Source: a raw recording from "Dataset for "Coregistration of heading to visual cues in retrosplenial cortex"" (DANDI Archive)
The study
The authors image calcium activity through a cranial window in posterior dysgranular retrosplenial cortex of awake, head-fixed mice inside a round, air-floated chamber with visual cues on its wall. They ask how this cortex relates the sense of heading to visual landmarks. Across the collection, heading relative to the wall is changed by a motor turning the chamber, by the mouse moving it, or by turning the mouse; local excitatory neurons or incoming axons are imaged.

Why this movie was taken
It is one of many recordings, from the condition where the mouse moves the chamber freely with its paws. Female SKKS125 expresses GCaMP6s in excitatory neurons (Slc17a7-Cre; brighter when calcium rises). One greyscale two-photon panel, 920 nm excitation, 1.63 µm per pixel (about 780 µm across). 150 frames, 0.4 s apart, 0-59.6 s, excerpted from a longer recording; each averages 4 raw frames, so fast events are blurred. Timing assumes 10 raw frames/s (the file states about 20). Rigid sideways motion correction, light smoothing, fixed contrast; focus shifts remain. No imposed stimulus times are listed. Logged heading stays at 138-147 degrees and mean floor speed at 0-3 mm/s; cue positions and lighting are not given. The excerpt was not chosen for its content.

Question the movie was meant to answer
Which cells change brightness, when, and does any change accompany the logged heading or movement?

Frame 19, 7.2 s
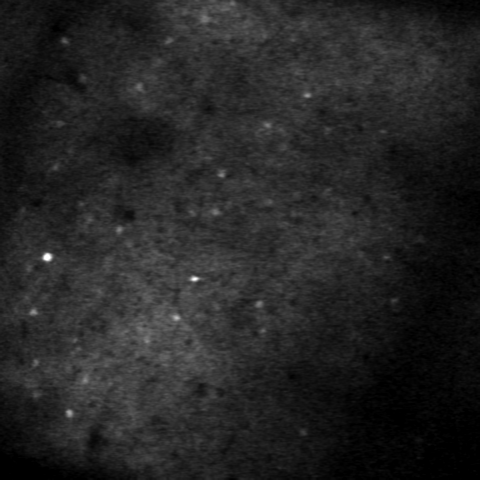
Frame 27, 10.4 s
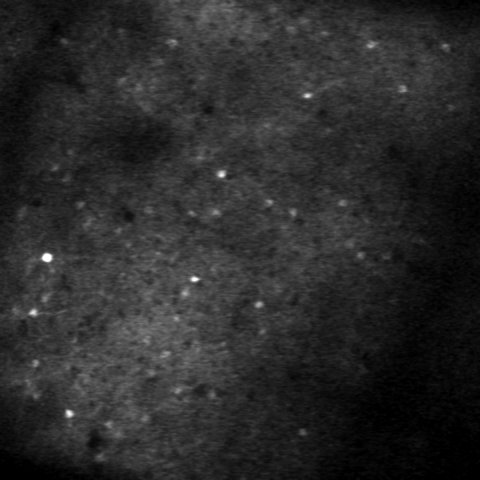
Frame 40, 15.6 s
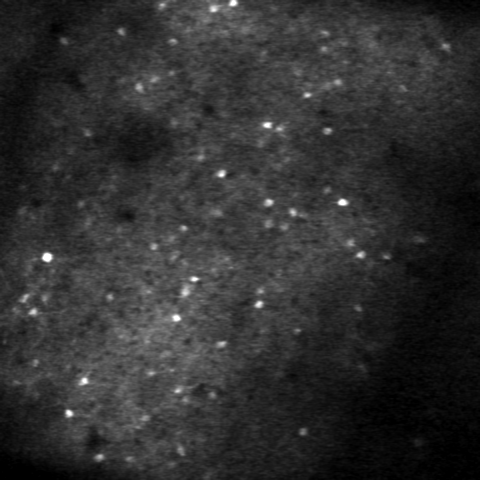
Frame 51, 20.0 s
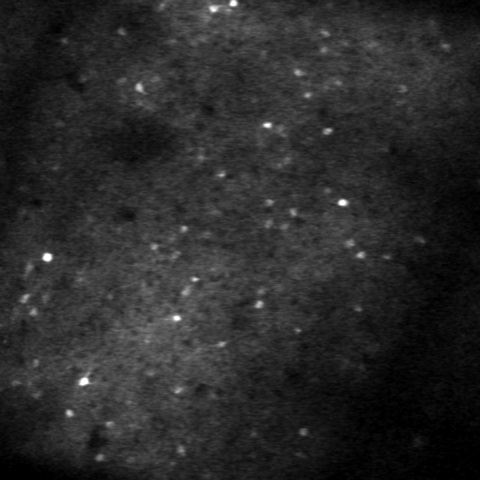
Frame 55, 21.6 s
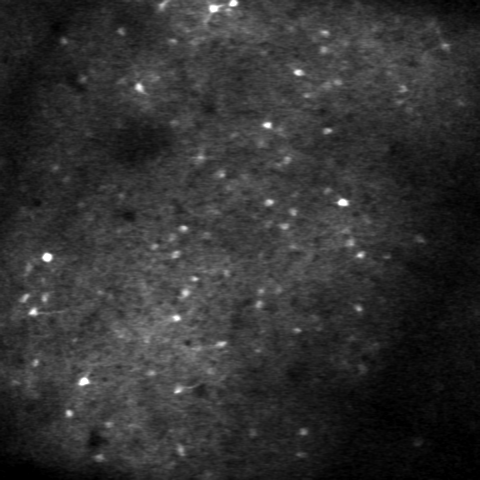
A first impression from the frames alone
Two nearby somata alternate, one visible in quiet periods and the other in active ones. In the sampled frames, A is visible at 4.8-10.0 s, is not evident through the active middle of the movie, and returns at 54.4-57.6 s. B shows the opposite pattern: it is visible in most sampled frames from about 24 to 52.8 s, absent at 54.4-57.6 s, and back at 58.4-59.6 s as A disappears. Note 17 recorded A's return but not B's complementary pattern. In one reading these are opposed members of a two-state network, with A a 'quiet-state' neuron suppressed during high population activity, possibly by lateral inhibition. In the other, the tissue moves along the depth axis and returns, so the two cells mark two imaging planes. The second reading would mean that part of the collapse near 54 s and the recovery at 58 s is focus change, contrary to the summary. Either outcome matters.

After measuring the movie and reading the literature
Two neighbouring brain cells only partly alternate
In one minute of film, one mouse brain cell brightened twice, both times while the whole field was fairly dim, and its neighbour followed the field's brightness in between, but two events in one cell cannot show that the cells oppose each other, and a small change of focus could not be ruled out.

Missing first: there is no z-stack, no calibrated focus step and no longer recording, so constant depth and recurrence are untested.

The two cells exist where the reader placed them, 62 µm apart, and the rough sequence is right: A early, B through the middle, A again near 54 s. Continuous traces show incomplete alternation. A makes two calcium events, rising at 3.6-4.8 s and 53.2-54.0 s, each decaying over seconds; its first tail lasts to about 24 s. B is silent until about 22 s, then active, and starts falling two seconds before A's second rise. Of 150 frames, 35 show A only, 74 B only, 12 both and 29 neither. Twelve is fewer than the 27 expected from independence, but neighbouring frames are not independent: the correlation, -0.52, is not unusual for slow one-minute traces (shift p about 0.11; 0.05 detrended) and falls to -0.33 without background subtraction. Strong opposition (-0.83) appears only after 53 s.

B resembles the 96 of 283 spots that track field brightness above 0.6; A is among the 13 below -0.4. Every one of A's 26 bright frames lies in the dimmer half of the movie, which favours a quiet-state cell. Against that, A's first peak is at a brief local maximum of the field, and A is low in other quiet frames. A is the only spot of 283 strongly raised in both quiet windows; chance overlap predicts about 0.5, and matches the count at looser thresholds. Eighty-three of 2,588 neighbour pairs are at least as opposed, and opposition is about as common between distant cells, here and in four other movies. Lateral inhibition is therefore unsupported.

Focus change is not supported as the main cause: at 54.4-57.6 s six spots brightened and 54 dimmed, dark-spot contrast held (-0.214, -0.209, -0.214), and A's shape was the same in both events. But the quiet windows' backgrounds are somewhat alike, the round cell dims by about 6%, and A falls unusually fast at 58 s. A small axial component remains possible.

Averaging four frames cannot make second-long opposite trends; excerpting leaves only two events. The source passages read do not discuss this. The nearest paper opened, PMC6458908, already describes neurons negatively coupled to slow population rate; also PMC9512619. Two events in one cell add nothing secure to that.

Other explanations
1) Quiet-state or state-suppressed neuron (global, not pairwise): about 18%. For: the occupancy, the dimmer-half result and the fast fall at 58 s above; A averages 33 in the quietest 20% of frames and 21 elsewhere. Against: 2 events only; first peak at a local field maximum; A is low (8-24) in several of the quietest frames (0-3 s, 20 s); count of such cells close to chance.
2) Depth shift as main cause: about 10%. Against: at 54.4-57.6 s, 6 spots brightened and 54 dimmed at 5-noise (7 and 102 at 3-noise), where I would expect a plane swap to bring in new cells too; two of the six were already active before; contrast of 344 dark spots was -0.214 before, -0.209 during, -0.214 after, and their change across 54 s (sd 0.042-0.048) matches adjacent blocks before it; lateral residual at most 0.4 px. For: background of the two quiet windows is more alike than to the active window (0.730 vs 0.685); the round cell dims by about 6% at 54.4-57.6 s and briefly more at 8-9 s; four of the six spots that brightened fell again at 58 s. A small axial component is not excluded.
3) Lateral inhibition between A and B: about 2%. B falls before A rises, B stays silent while A decays, neither is bright in 29 frames, and opposition does not depend on distance. Never manipulated, so untested as a mechanism.
4) Heading and floor speed barely vary (138-147 degrees, 0-3 mm/s), so they cannot decide.

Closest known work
Nearest: PMC6458908 (passages opened): mouse prefrontal neurons couple to slow population rate with bimodal phase, a positively and a negatively arousal-coupled population, and it cites the same in V1. Same: a slow, negatively coupled minority. Differs: long spike recordings with pupil and many cells. What would be left as new is only the cortical area, and two events cannot establish it.
PMC9512619 (passages opened): two-photon visual cortex, 21.3% of neurons 'depressed' and 12% 'active' after fidgets; behaviour-aligned, unlike here.
PMC8143210 (passages opened): pyramidal subpopulation raising calcium in slow-wave sleep while most decrease; sleep is not recorded here.
PMC7318612 (passages opened): axial motion gives false opposite signals in boutons, while somata of about 10 µm change relatively little over a few microns; the known form of the focus rival.
PMC5557927 (passages opened): retrosplenial place-like cells; no direct match in passages read.
PMC6557841 and PMC13171287 (abstracts only): population coupling differs among cells.

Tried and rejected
Quiet-window depth templates stepped at their own times because each contains its own frames; replaced by split-half and dark-spot tests. A check's mask covers 30% of the field and includes neuropil, so its quiet-quiet excess is not a clean depth reading. In the other four movies r<=-0.5 pairs exceed the shifted null, but equally near and far, so this is shared slow modulation, not local opposition. Shift null for cells raised in both windows: rejected as unfair. Data handling: averaging 4 raw frames blurs rises to about 0.4 s but cannot create second-long opposite trends; local background subtraction deepens A's negative correlations (-0.28 to -0.50 with the field); the one-minute excerpt leaves only two A events. No projection is involved. Spots were detected automatically, not curated.

